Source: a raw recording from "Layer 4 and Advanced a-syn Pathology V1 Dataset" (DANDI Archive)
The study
Alpha-synuclein preformed fibrils, which seed Lewy-like aggregates, were injected into mouse primary visual cortex (V1), and neuronal calcium was imaged there in vivo months later. Thy1-jRGECO1a mice were used for the advanced stage, 11-13 months after injection.

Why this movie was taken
It is one of many runs collected to follow V1 activity; it was not chosen for what it shows and may be uneventful. It is a spontaneous activity run in live mouse 1167, 12 months after injection; the file does not say whether this mouse got fibrils or was a control. Two-photon imaging of jRGECO1a, a red calcium indicator in excitatory neurons that brightens when they fire; it does not label aggregates. Left: fluorescence, fixed contrast. Right: same field, rise above each pixel's 30th percentile in this clip, black 0% to white +16%; fine speckle is noise, embossed edges are tissue motion. The clip is 150 frames, 0 to 59.6 s, 0.4 s apart, cut from a longer run (raw frames 921-1520 of 3000). Each frame averages 4 raw frames, with smoothing in time and space, so brief events are blurred. Frames were rigidly aligned (largest shift 2 px); bleaching was not corrected. Scale not recorded; the picture may be rotated or mirrored.

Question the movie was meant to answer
Does fluorescence change during this minute without a recorded stimulus, and if so where, when and over what area?

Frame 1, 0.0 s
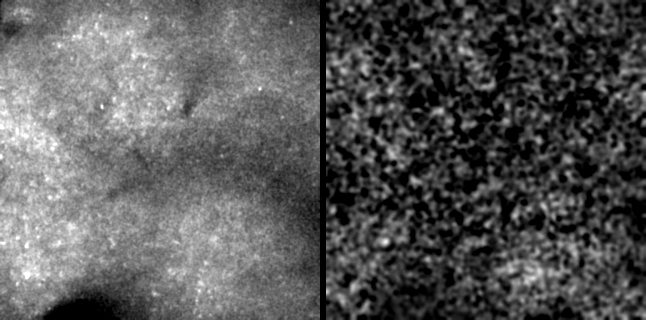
Excitatory neurons of this mouse's V1 form a dense felt of dendrites and axons here, and their jRGECO1a makes the tissue glow as a diffuse haze with fine bright points, with few if any cell bodies resolved. Many points are probably lysosomes: jRGECO1a is known to build up in neuronal lysosomes as bright puncta that hardly respond to calcium (PMC4846379), and does so in Thy1-jRGECO1a mice (PMC6181368). Boutons, cut processes or age-related autofluorescent granules could look alike, and nothing here marks any of them as an aggregate. The dark, soft-edged bands and the black area at the field's margin are probably blood vessels, which lack indicator and shadow the tissue beneath them.

When these neurons fire, calcium enters through voltage-gated channels, binds the sensor and brightens it, then is pumped out over a fraction of a second to seconds. Without a stimulus, V1 is known to stay active through recurrent and thalamic input and shifts in arousal, often recruiting many neurons together. Alpha-synuclein normally sits at presynaptic terminals; seeded aggregates could alter this activity, but this animal's treatment is unknown and one run cannot show an effect.

At the start the whole neuropil sits about 3% above its own baseline for the clip, and one broad region, beside the black area and out to the nearest corner, is higher at 5 to 6%, without a cell-shaped outline. It may be the tail of shared local activity, but slow drift, focus change or bleaching could also produce it; its time course should help decide.

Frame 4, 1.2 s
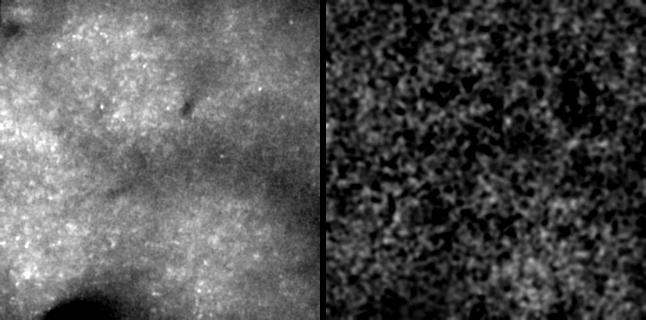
The neuropil patch beside the vessel-like black area keeps its raised level, so the neurons feeding it are not clearly ending a burst. The patch slips from about 5.6 to 4.6% above baseline by 1.2 s, but the whole field slips with it, from 3.1 to 2.5%, so the patch still stands about 2% above its surroundings. No spread, cell body or single process stands out. In Thy1-jRGECO1a mice the indicator's signal halves within about 0.1 to 0.2 s after firing stops (PMC6181368), so the remains of one shared bout should have gone by now. Repeated firing, a small focus offset, blood-volume change or bleaching fit a lasting offset better.

Elsewhere the excitatory neuropil shows no coordinated event. The speckle also looks calmer after the first frame, probably because that frame carries less time-smoothing. The bright points and dark vessel-like bands hold their places, so gross tissue movement is small.

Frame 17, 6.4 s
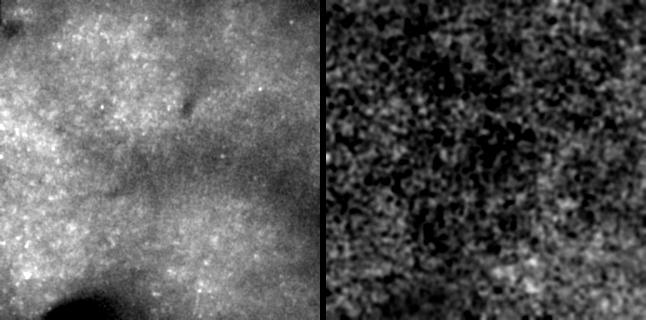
The neuropil beside the vessel-like black area holds its offset of roughly 2% above the rest of the field through 6.0 s, so its source is lasting rather than a single burst. Its waxing and waning is mostly shared: the whole neuropil rises slightly near 2.0 and 4.4 s and is lowest at 6.0 s. At 6.4 s something different appears, a faint rise that is strongest in the corner on the side of the patch away from the black area, and weaker in the patch itself. One frame cannot show whether that is real spread, and no cell body or process stands out.

jRGECO1a dims within a fraction of a second of a burst, so if the patch's offset is calcium, the local dendrites and axons must be firing repeatedly or continuously. A lasting offset fixed to one place fits slow focus drift, a change in blood volume or vessel width, or patchy bleaching at least as well. The small field-wide swings could be shared firing, since neuropil signals in mouse V1 are known to be highly coherent over at least 200 micrometres (PMC5519560), or small brightness changes of other origin.

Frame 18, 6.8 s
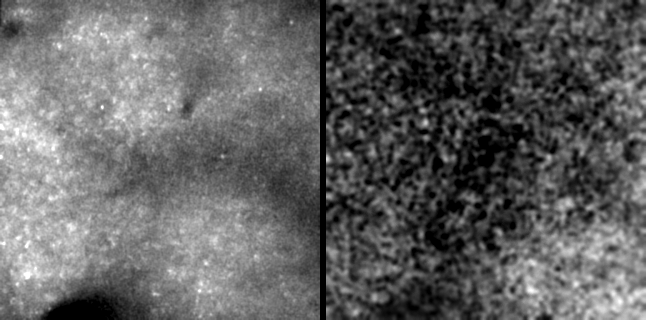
The excitatory neurons feeding the neuropil beyond the persistent patch, on the side away from the black vessel-like area, are probably becoming active together. The corner jumps to about 9% above its level at 6.0 s, and the rise fades with distance: about a third of the field gains 3% or more, a seventh gains 5% or more, an arm extends along the field's edge, and the most distant neuropil gains only 1 to 2%. Each frame borrows from its neighbours, so most of the faint rise at 6.4 s is this event smeared backward; the true onset lies within about 0.4 s.

A rise this fast rules out bleaching and slow drift for the new component. It fits calcium entering many dendrites and axons during a shared burst, which would explain why no cell body or process stands out. The added light is a smooth haze: the fine bright points hardly brighten, as expected if many are unresponsive lysosomal deposits, though out-of-focus neuropil could contribute. The pattern of points and vessel shadows does not change or shift, which argues against movement either sideways or in depth. A graded rise from one corner is also not a simple change in illumination.

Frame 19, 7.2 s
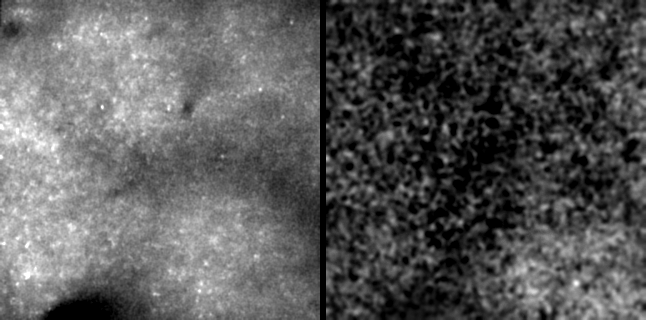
The broad rise in the neuropil is already subsiding, so the neurons feeding it have passed the peak of a brief shared burst. The raised region dims across most of its area, from about 9 to 5% above its earlier level in the corner, and its extension along the field's edge fades too, while the original patch stays above baseline. Much of what remains is time-smoothing from the peak, so the real fall is steeper, as expected when firing stops and calcium extrusion and jRGECO1a unbinding take over. The fine pattern of points and vessel shadows still matches the rest of the clip, so a depth shift that reverses is not supported. The quiet neuropil elsewhere also darkens by under 1%, so a weak field-wide component accompanied the local one.

One point within the patch, already brightening at 6.8 s, reaches its maximum now as its surroundings dim. It could be an active bouton or a cut dendrite that outlasts the shared burst, but noise or a granule shifting slightly is not excluded. No cell body lights up, and vessel shadows stay in place.

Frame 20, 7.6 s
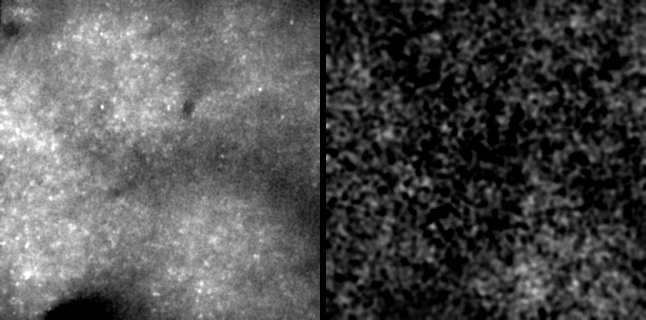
The neurons feeding the broad region of neuropil have stopped firing together, and their calcium is back near its level before the burst. The corner is again within about 1% of its value at 6.0 s, the extension along the field's edge is gone, and the raised area has shrunk to the original patch near the black vessel-like area. The rise and fall together fit within about 0.8 s, most of it in a single 0.4 s step once smoothing is allowed for. That suits a short burst read by jRGECO1a, whose signal halves in about 0.1 to 0.2 s in Thy1 mice (PMC6181368). Bleaching, drift and vessel dilation would be slower or would not reverse like this.

The bright point of 7.2 s keeps its place and weakens, but is still raised after its surroundings have recovered. It lasts longer than smoothing of one noisy frame would, which suits a bouton or cut dendrite, though a granule moving briefly could do the same. The patch's remaining offset, about 2% above the rest, shows a slower component beneath the transient.

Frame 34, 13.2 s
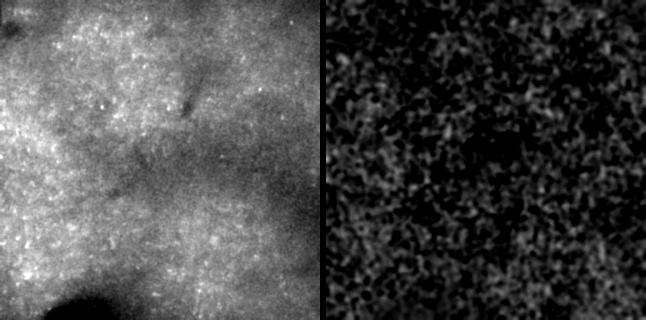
The neuropil patch near the vessel-like black area loses part of its lasting offset while the whole field dims. The patch stays about 2% above its surroundings through 10.4 s; between then and 13.2 s it falls from 4.6 to 2.2% above its own baseline, and the field from 2.5 to 1.1%, leaving the patch about 1% higher than the rest. The corner beyond it fades less and is still nearly 4% above baseline. A decline over several seconds is far slower than calcium clearance after one burst, so a neural account needs repeated firing that gradually tapers off. Bleaching, slow focus drift or a change in blood volume could each account for part of it.

The small dark vessel-like profile mid-field narrows slightly late in this fade, without a clear change in length. A small movement or a change in vessel width could do that, but the surrounding pattern of bright points stays matched, so this does not establish a focus change as the cause of the slow component.

A thin line at the patch's edge at 8.4 s could be an active process, but it is gone by 9.6 s and too faint to call.

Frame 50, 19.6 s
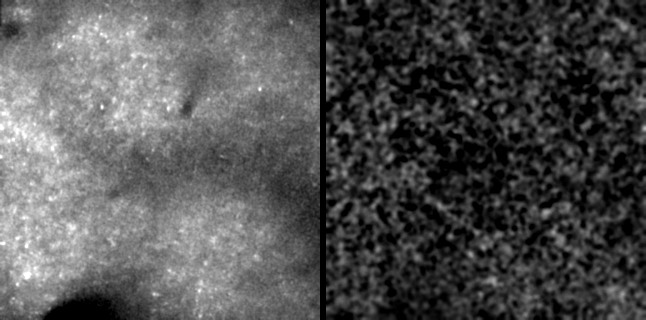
The excitatory neurons show no large shared burst over these six seconds, but the corner that led the burst at 6.8 s gives a faint echo. Its neuropil rises from about 3 to 5% above baseline at 14.4 s and is back near 2% by 15.2 s, much smaller than before. The same place and similar brevity suit a weaker bout in the same local group, although it only modestly exceeds the flicker and no cell body or process stands out.

From the low at 15.2 s the neuropil climbs slowly by about 1.4% over most of the field to 17.2 s and hovers there, without a sharp onset or a defined patch. Weak, loosely shared firing could do this, but so could a small brightness change. At 19.6 s it turns up more quickly, again most at that corner, too late here to judge.

The faint tail of the small vessel-like profile mid-field varies in visibility, clearest at 17.6 s. The tissue's fine pattern otherwise holds its place, so these changes give no sign of a movement large enough to explain the brightness.

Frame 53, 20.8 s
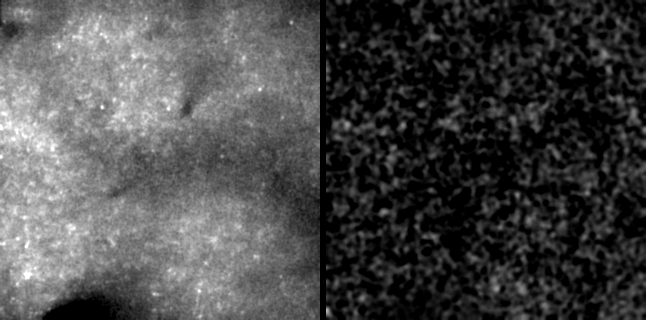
Excitatory neurons feeding the corner that led the 6.8 s burst probably fire together again, more weakly. At 20.0 s the neuropil there peaks at about 3% above the field's own change, with an arm along the same edge, and it has mostly fallen by 20.8 s. The layout resembles the earlier event and the size is about a third of it, well above that corner's usual flicker. A second brief, local rise in the same place makes a recurring local source likelier, whether shared input to one group of neurons or some local tissue effect. No cell body or process stands out.

The slight field-wide elevation ends at the same time: the neuropil falls from about 2.7 to 1.0% above baseline over 0.8 s almost everywhere. Neurons leaving a slightly more active state together could do this, as calcium clearance and jRGECO1a unbinding are fast enough.

A thin oblique vessel-like shadow in the dark band looks crisper as the neuropil dims, but the fine bright points do not change, so a focus shift is possible rather than shown.

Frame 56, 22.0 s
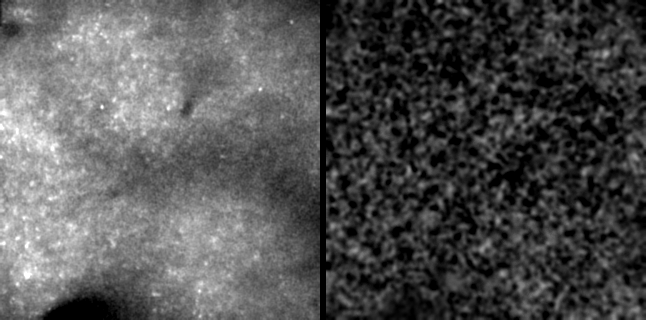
The neuropil rises again over nearly the whole field, by about 1.5% between 20.8 and 22.0 s, but no distinct group of excitatory neurons is seen to be recruited. The rise steepens between 21.6 and 22.0 s. It is slightly larger at the dark band's wide and tapering ends, and the tissue bordering the black vessel-like area rises too. It has no leading edge, and no cell body or process stands out.

Weak, widespread firing, as in a small change in arousal, could raise calcium this way; neuropil in mouse V1 is known to fluctuate coherently over at least 200 micrometres (PMC5519560). A small change in light reaching the tissue or detector would be just as uniform. The thin oblique vessel-like shadow in the dark band blurs a little, but the fine bright points keep their pattern, so movement in depth is not shown to carry the signal. The faster, localised rise at 6.8 s remains the better candidate for shared neural activity.

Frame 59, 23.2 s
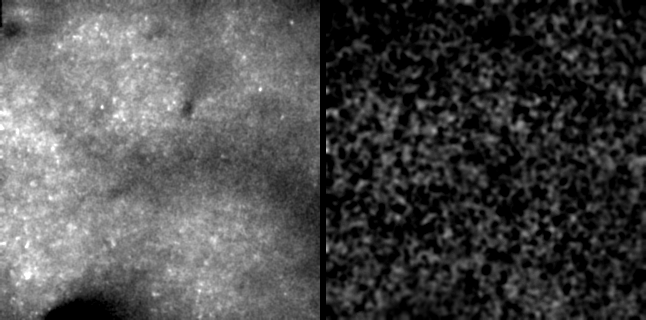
The neuropil's weak field-wide rise peaks at about 22.4 s, near 3% above baseline, and then reverses, and again no particular group of excitatory neurons is seen to drive it. By 23.2 s the field has lost about half of that height. The fall is similar almost everywhere, and tissue at the margin farthest from the black vessel-like area, which peaked slightly earlier, is the first to reach baseline. A faint elevation lingers nearer the dark band and the black area. The rise and fall take about two seconds together, so a few loosely shared volleys of firing, followed by calcium clearance, would fit, but no cell body or process leads either phase.

A small dark profile near that far margin deepens from 22.8 s and weakens again within about two seconds, and the vessel-like shadows elsewhere vary slightly. A vessel may be changing width or passing through the focal plane there. Across the field so far, however, how dark or crisp these shadows look does not follow the neuropil's brightness, so they do not identify the cause of the swing. A change in arousal could alter both posture and firing.

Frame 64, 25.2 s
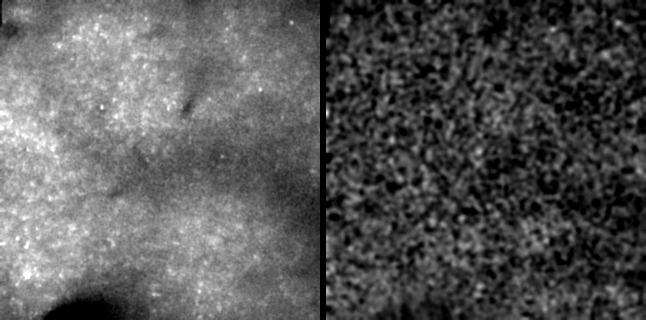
The neuropil reaches a low near 24.0 s and then brightens again over the whole field, without a clear group of excitatory neurons leading. Most of the climb, about 2%, falls between 24.4 and 25.2 s. It is similar on both sides of the dark band and somewhat larger near the band's tapering end. Weak, widespread firing could raise calcium at this pace, but no cell body or process stands out. This is the second field-wide rise of similar size in about three seconds, which would suit slow shared fluctuations in network state but also a fluctuation in light level.

A faint rise beside the small mid-field vessel-like profile at 24.0 to 24.8 s, partly arc-shaped at its end, merges into the general brightening. The profile looks narrower at about the same time, so a shifting vessel edge is likelier than local firing at that spot.

A thin dark streak also appears in the dark band as the neuropil brightens, the opposite of the shadow that sharpened during the dip at 20.8 s. Vessel sharpness is therefore a poor guide to brightness, and shared activity remains possible.

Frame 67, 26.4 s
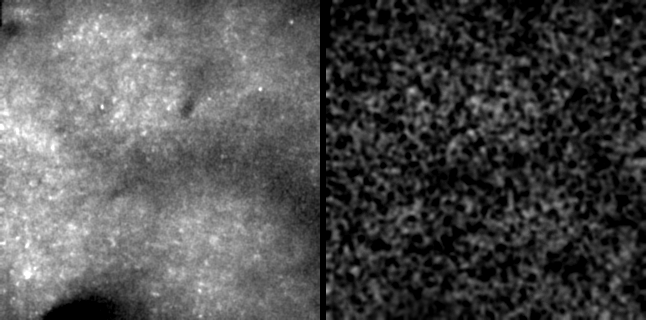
The neuropil loses much of the rise it gained by 25.2 s, without a clear group of excitatory neurons behind the change. Its signal holds at 25.6 s, then falls by about 1% through 26.0 and 26.4 s, most near the dark band's tapering end and less in the neuropil across the band from the black vessel-like area, where a faint, borderless elevation remains. Calcium clearance after weak shared firing could act this fast, and so could a small change in light level. No cell body or process stands out.

The tissue slips sideways by a small fraction of a bright point's width as the fall proceeds. The thin dark streak in the band fades and the oblique mid-field profile softens over the same interval, so a small movement probably alters these shadows. A small arc-shaped rise at 26.4 s lies where the streak was, and is better explained by that shadow's shift or loss than by an active dendrite. Equal sideways slips at other moments brought no such dimming, so the slip alone does not explain the neuropil's fall.

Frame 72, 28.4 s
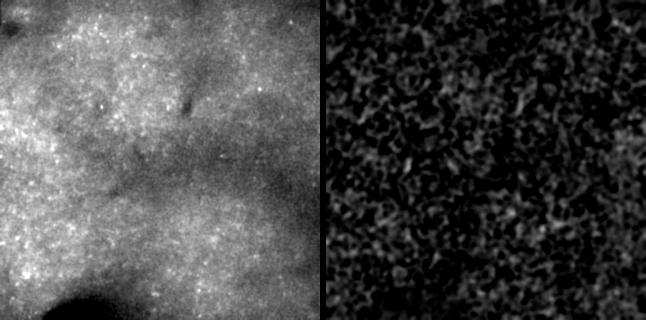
The excitatory neuropil finishes losing its weak elevation, with no new shared burst. The faint rise across the dark band from the black vessel-like area fades gradually from 26.8 s, and by 28.4 s most of the tissue is near baseline. Calcium clearing after weak, widespread firing could end this way, but a decline over about two seconds without a border or a leading cell fits a small depth change just as well.

Several short, curved or straight rises appear at 28.0 s and persist, mostly weaker, at 28.4 s, so they are not purely frame-to-frame noise. One lies directly alongside the small mid-field vessel-like profile, which has become narrower and more upright. That sliver is probably neuropil uncovered as the vessel's edge shifts or its section through the plane changes. The others, near the dark band, could be short lengths of active dendrite or axon, but their appearance together with this shift makes movement the likelier cause.

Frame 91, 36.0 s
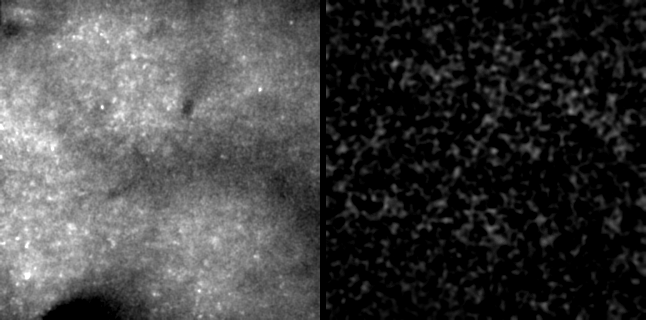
The excitatory neurons show no clear shared burst over these 7.6 s, and the neuropil ends near baseline. It drops by more than 1% to a low at 29.2 to 29.6 s, rises weakly over most of the field to about 31 s, then subsides unevenly through 36.0 s. The level ends lowest on the black vessel-like area's side of the dark band and at the band's wide end, while faint elevation lingers across it. Weak, unsynchronised firing could leave such a pattern, but so could small changes in focus or light level. Slow bleaching may add to the decline, but cannot explain the rise near 31 s.

One small cluster of neuropil near the tapering end of the dark band stands out at 30.8 s and is gone by 32.0 s. A brief local bout of firing would clear that fast, but it barely exceeds the speckle and has no cell or process outline.

The short slivers seen at 28.4 s are gone by 29.6 s as the sideways slip relaxes, which supports movement as their source. The mid-field vessel-like profile is longer at 29.6 s and more compact at 36.0 s. That could be a small movement or a change in the vessel, and neither state goes with a particular neuropil level.

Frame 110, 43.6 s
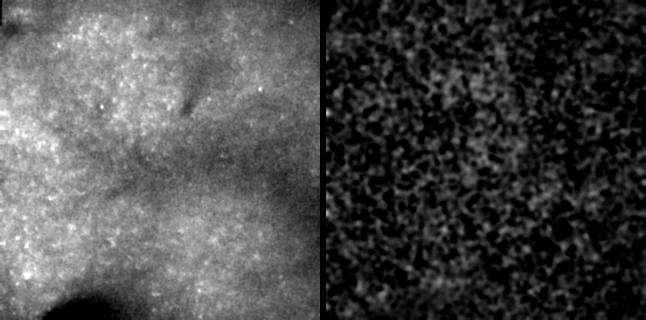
The excitatory neuropil passes through a brief field-wide dip and then a weak, broad rise, with no distinct group of neurons driving either. After a small rise to 38.0 s it falls by about 1.6%, mostly within 0.8 s, to a low at 39.2 s, and has recovered by 40.4 s. The dip touches all parts of the field. A pause in shared firing could do this, since the neuropil's calcium falls quickly without fresh spikes, but a brief loss of light or a small movement would look alike.

By 41.2 s a faint elevation appears near the tapering end of the dark band. At 43.6 s it is strongest in the middle of the band and the adjoining neuropil across it from the black vessel-like area, with a fainter rise over much of the field. A build-up over two to three seconds, with no border, lit cell body or process, is slower than the burst at 6.8 s and suits weak, unsynchronised firing, perhaps with a change in arousal. The mid-field vessel-like profile is narrow and oblique again at 43.6 s, but that has accompanied both bright and dim moments. The level reached stays below the earlier field-wide peaks, so a slow decline such as bleaching may lie under these swings without causing them.

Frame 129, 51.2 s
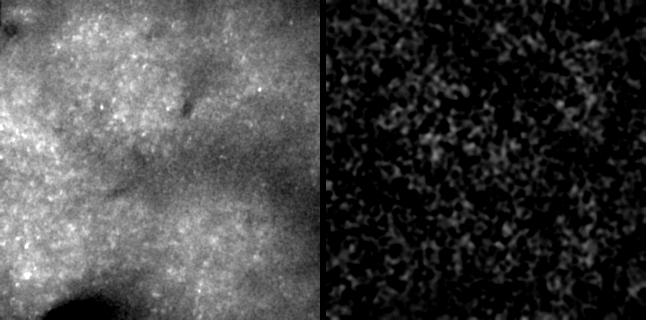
The broad, weak rise in the excitatory neuropil peaks near 44 s, then ends without any clear group of neurons having driven it. It covers most of the field at 44.8 s, strongest in the middle of the dark band, eases to 46.0 s and falls by a further 1% or so through 47.6 s. A rise held for several seconds would need repeated, loosely shared firing, because jRGECO1a and calcium clearance would end a single burst sooner. The fall is compatible with that firing stopping, but no cell body or process stands out.

Afterwards the neuropil only flickers around baseline, lowest near the black vessel-like area at 47.2 and 50.0 s. Small clusters by the dark band at 48.8 s do not hold their shape, so they are not convincing local activity. The tissue rocks sideways by small amounts through this period, and the vessel-like shadows vary in sharpness, but neither follows the neuropil's level. Movement is therefore not shown to cause the fall, though a small focus or light change cannot be excluded. Bleaching may lower the late baseline, but is too slow for the drop itself.

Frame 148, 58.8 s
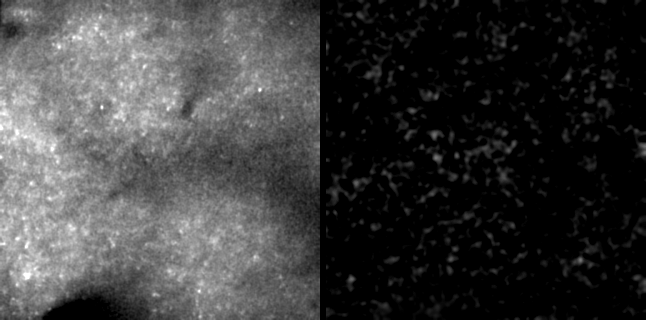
The excitatory neurons end the minute without another shared burst, and the neuropil settles to its lowest sustained level. Weak flicker persists through 54 s, the field drops by about 1% to 55.2 s, recovers part of that by 56.8 s, then subsides again through 58.8 s. Neuropil at the wide end of the dark band is lowest throughout, about 3% below its baseline at the end, while faint elevation is clearest around the band's middle at 56.8 s. No cell body or process stands out.

Less background firing could lower resting calcium like this, but uncorrected bleaching or slow focus drift could too. The decline runs through the whole clip beneath the faster swings, from about 3% above to 2% below baseline, which fits bleaching or drift at least as well as a gradual fall in firing. The mid-field vessel-like profile and the fine bright points keep their places, although a thin oblique shadow in the band comes and goes around 53.6 s.

A small spot at the field's edge, where the band meets it, is faint at 57.6 s and brighter at 58.8 s. It could be a local process, but alignment at the image border is likelier. The rise at 6.8 s, with its weaker echo at 20.0 s, remains this minute's best candidate for shared activity.

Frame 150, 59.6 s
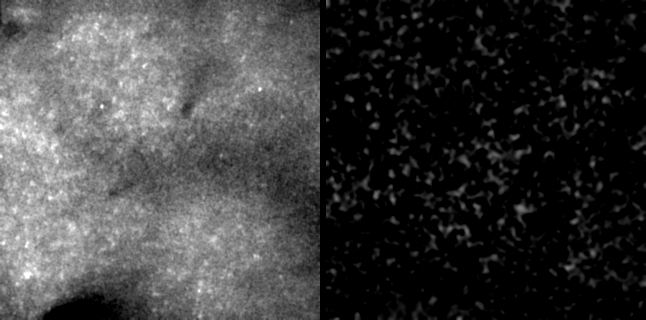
The excitatory neurons do not visibly change their shared activity in these last 0.8 s, and the neuropil stays near the low level reached by 58.8 s. Its speckle dims slightly at 59.2 s and is crisper at 59.6 s, without a patch, cell body or process. This probably reflects less time-smoothing at the clip's end, as at its start, rather than new firing. Neuropil in and around the middle of the dark band keeps its faint relative elevation, while tissue beside the black vessel-like area and at the band's wide end remains lowest. The mid-field vessel-like profile barely changes, so there is no sign of a large depth shift.

The spot at the field's edge fades by 59.2 s and is nearly gone by 59.6 s. That brief course could suit an active process, but its place at the border still favours alignment.

The minute therefore ends quietly, about 5% below where it began. Its broad swings could be weak shared firing or small changes in light or focus, and visible movement of vessels or bright points did not account for them.

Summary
Excitatory V1 neurons fill this field with fine dendrites and axons, whose jRGECO1a brightens when firing admits calcium and dims as calcium is cleared. Spontaneous firing shared by many of these processes should therefore appear as a diffuse rise in the neuropil, and no cell body was seen to activate.

The clearest event is brief and local. Between 6.4 and 7.6 s, most of it within one 0.4 s step at 6.8 s, the neuropil in one corner rose about 9% (more before time-smoothing) and returned. The rise faded with distance; about a third of the field gained 3% or more and the far side only 1 to 2%. At 20.0 s the same corner rose again by about 3%, with a similar layout, and a fainter, uncertain rise came at 14.4 s.

Two slower patterns lie around this. Weak field-wide swings of 1 to 2% peaked near 20.0, 22.4, 25.2-25.6, 31 and 44 s, with dips near 29.2 and 39.2 s. Beneath them the whole neuropil declined by about 5% over the minute, more steeply in the patch near the black, vessel-like area and the corner, which is why that region looked raised at 0.0 s. The patch's excess, about 2% early on, faded gradually over some 25 s.

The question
The movie answers this partly. Fluorescence does change without a recorded stimulus. The clearest change, at 6.8 s, is centred on the corner beyond the early patch and runs along the field's edge; a smaller one follows in the same place at 20.0 s. The swings, such as 22.4 and 25.2 s, cover nearly the whole field weakly, and the near-dark rise map at 59.6 s shows the net decline. A shared burst of firing is the best reading of the 6.8 s event: its course suits jRGECO1a, whose signal halves in about 0.1 to 0.2 s in Thy1 mice (PMC6181368), and the fine pattern of points and vessels did not change as a focus shift would predict. Brief neuropil rises also occur in another spontaneous run from this mouse. It is not proven, because no active cell confirms it. The swings could be coherent neuropil activity, known in mouse V1 over at least 200 micrometres (PMC5519560), or light-level or focus changes. The decline fits bleaching, and other runs of this dataset also fall over a minute, but reduced firing or drift is possible. One run from an animal of unknown treatment says nothing about alpha-synuclein.

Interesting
1. The 6.8 s rise favours one corner of the neuropil and recurs there, smaller, at 20.0 s. It could reflect shared input to a local group of neurons centred outside the field. Confidence is moderate for the 6.8 s event and low to moderate for the recurrence. Tests: look for repeats across all 3000 raw frames, record a calcium-insensitive reference channel, image a wider field, and track pupil and running.

2. The vessel-like shadows, including the mid-field profile, vary slightly in shape and sharpness, yet this does not follow the neuropil's brightness. I am fairly confident that visible movement is not what drives the swings, but a purely axial shift too small to alter the pattern is not excluded. Tests: label the plasma, take fast z-stacks, and record breathing, posture and laser power.

3. Many bright points keep their places throughout, from 0.0 to 59.6 s, and hardly brighten at 6.8 s while the haze around them does. Many are probably lysosomes loaded with jRGECO1a, which are known to respond poorly to calcium (PMC4846379); boutons, cut processes or lipofuscin are alternatives, and nothing here identifies them as aggregates. Tests: measure emission spectra, image indicator-negative littermates of the same age, and stain the same tissue for LAMP-1, phosphorylated alpha-synuclein and lipofuscin.

